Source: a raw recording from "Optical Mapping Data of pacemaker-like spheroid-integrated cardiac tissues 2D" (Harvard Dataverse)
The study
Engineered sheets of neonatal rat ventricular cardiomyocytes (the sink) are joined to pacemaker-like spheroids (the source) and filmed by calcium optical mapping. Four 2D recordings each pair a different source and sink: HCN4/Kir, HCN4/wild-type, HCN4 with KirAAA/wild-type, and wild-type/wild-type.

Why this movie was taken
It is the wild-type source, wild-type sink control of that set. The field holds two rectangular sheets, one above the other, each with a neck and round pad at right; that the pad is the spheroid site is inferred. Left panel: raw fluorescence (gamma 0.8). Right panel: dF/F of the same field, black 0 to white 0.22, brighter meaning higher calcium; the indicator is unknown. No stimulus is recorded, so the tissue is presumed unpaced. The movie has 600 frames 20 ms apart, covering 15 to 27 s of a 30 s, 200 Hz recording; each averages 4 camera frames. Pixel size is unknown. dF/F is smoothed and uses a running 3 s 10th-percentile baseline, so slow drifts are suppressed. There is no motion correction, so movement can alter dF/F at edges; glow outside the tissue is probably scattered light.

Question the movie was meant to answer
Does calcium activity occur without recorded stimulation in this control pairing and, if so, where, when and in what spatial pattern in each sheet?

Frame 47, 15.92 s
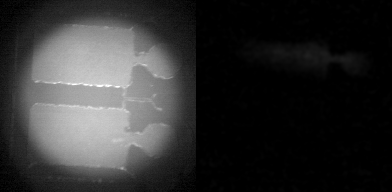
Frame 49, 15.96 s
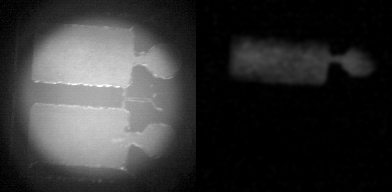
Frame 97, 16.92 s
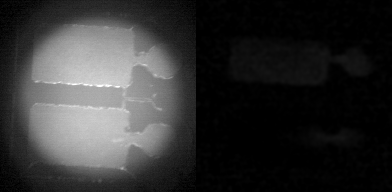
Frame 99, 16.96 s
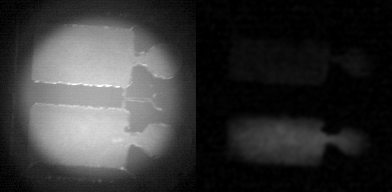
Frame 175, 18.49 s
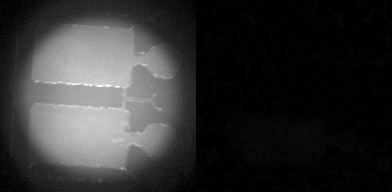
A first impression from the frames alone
A recurrent focus inside the wild-type sink drives all four upper beats and captures the pad. Frames: beats 2, 3 and 4 (19.41, 21.77, 24.10 s) each open as a small patch at nearly the same place within the sheet while the pad is still essentially dark. The notes put beat 1's first faint patch (15.90 s) there too. Neck and pad join within tens of milliseconds, so the presumed source follows the sink. The same site firing after intervals of about 3.5, 2.4 and 2.3 s suggests a local substrate rather than random triggers. Inference: cells bordering silent tissue have fewer excitable neighbours to charge, so load may be lower there. Knowledge: neonatal ventricular myocytes can beat spontaneously, and edge or corner onsets have been described in a similar design (noted earlier), so the new part is the repeated match to the border of a non-responding strip.

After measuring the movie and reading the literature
Control heart sheet paces itself from its edge
In one unmodified control tissue, all four spontaneous beats of the upper sheet (three clearly, one less so) begin at one spot on the sheet's edge near the neck and reach the round pad, where the pacemaker cells presumably sit, only afterwards; this is a familiar habit of cultured rat heart cells.

What cannot be tested comes first. There is no voltage, neck cutting, staining or 200 Hz map, and no second control recording, so the cause and its generality are open.

What is seen: in this one control sheet, 4 of 4 beats show their first calcium on the outer flank near the neck-side corner, within about 5 px in x and 3 px in y. Three are clean. In beats 3 and 4 the focus has reached 34-39% of its later level when the neck is at 2-3% and the pad at zero. Interpolated crossings put neck and pad behind the focus in 4 of 4 beats at five thresholds. Beat 1 is weaker: its lags fall to 2-5 ms at 40%, a fixed threshold puts neck and focus level, and one map moves its origin inward. Its claim rests mainly on frame 46.

Could processing make this? Averaging four camera frames limits order to about one 20 ms frame, which matters for beat 1. Smoothing blurs the site and cannot fix distance from the edge. The running baseline is not the cause: raw fluorescence shows the same site, though its first frames are near noise and only the second frames (4.5-5.1% against a null maximum of 1.7%) are strong. The excerpt omits 18 of 30 s, so other origins may exist there.

Comparison: HCN4-type sources on wild-type sinks gave 62 of 62 onsets on the neck/pad side, so the method detects pad-side starts. HCN4/Kir was silent. Against a general rule, the other control sheet's only beat began at neck/pad. Firing is not clock-like: 3.48, 2.36, 2.32 s, then over 2.8 s without a beat.

The strip does not respond detectably, but most of its border does not fire, and the lower sheet's inner-flank strip is activated late. A silent border is thus not sufficient. Raw pre-beat slopes at the focus exceed mid-sheet in 4 of 4 beats, which could favour a diastolic drive but may be smaller decay at the edge. Edge or corner position explains the site equally well.

The kind of event is known. Control spheroid cocultures fire mostly from sink corners (PMC6864514); rat monolayers start at outer electrodes (PMC5644204), murine ones at the edge (PMC9541716), and restricted sites can persist (PMC4452796). The record reports no result. Only the match to a silent strip, at one site, is left as new. The deciding test is the full 200 Hz recording plus voltage, neck cutting and staining across the strip border.

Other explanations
1) Border or injury current from depolarised or non-myocyte cells in the strip, about 10%. For: the focus abuts it; the raw pre-beat slope at the focus is above mid-sheet in 4 of 4 beats (0.23 v 0.03, -0.79 v -0.88, -0.69 v -1.14, -1.29 v -1.67 %/s), which could be a slow diastolic rise. Against: other silent borders do not fire; the smaller transient and decay at the edge may explain the slope, and the far outer flank (x 38) also slopes up before beat 1 (0.28).
2) Pad or deep cells start it unseen, about 4%, more for beat 1. For: 20 ms frames, neck about 20 px away, beat 1 nearly level. Against: in beats 3-4 neck and pad are at 0-3% when the focus is at 34-39%; neck precedes pad.
3) Motion, smoothing or edge artefact, about 3%. For: low-signal edge, no motion correction, first frames weak in raw. Against: raw second frames are 4.5-5.1% against a null maximum of 1.7%, and the patch grows into the wave.
4) Unrecorded external trigger, about 3%. Pacing is only inferred absent; irregular intervals and an unsynchronised lower sheet argue against it.

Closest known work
Nearest: PMC6864514 (opened, passages), Grandy et al. 2019, TBX18 spheroids on neonatal rat ventricular sinks, Rhod-2 mapping. Same: in control GFP spheroid cocultures 'spontaneous Ca2+ waves mostly arose from the corners of the sink' in design (i), 8 ± 6% of beats from the source; in limited-contact design (ii) most control beats came from the sink. Different: no silent strip and no beat-by-beat return to one point in the passages read. The Fig. 5c caption (baseline activation maps) suggests a comparable picture; not viewed.
PMC5644204 (opened, passages): rat monolayers on electrodes; activity 'originated from one of the outer electrodes and never from the center', plus an injury-current idea. Different: no pad; seeded progenitor cells.
PMC9541716 (opened, passages): murine cultures, peripheral origin, but the site switches often. Different: here it stays over four beats.
PMC4452796 (opened, passages): spatially restricted ectopic sites, 1.3 ± 0.3 per culture on glass, about 2.8 on PDMS; one glass example keeps one site. Different: no pad.
Left as new: only the coincidence of the site with a silent strip, n = 1 site.

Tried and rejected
Silent strip as panel misalignment: rejected, other sheet edges coincide. Strip response as real calcium: not resolved above scattered light. Pre-beat ramp at the focus: my earlier 'none' was too strong. The focus/mid ratio looks flat until about 20 ms before onset, but fitted raw slopes exceed mid-sheet in 4 of 4 beats, confounded by decay from the previous beat; left open. Failed local events before beats 2-4 or after 24.12 s: none clear (its first window, frames 80-90, lies on beat-1 decay and is not used). The pooled thresholded centroid in a check was discarded: it included stray pixels outside the tissue. Searches on silent-border foci gave mainly models and reviews.

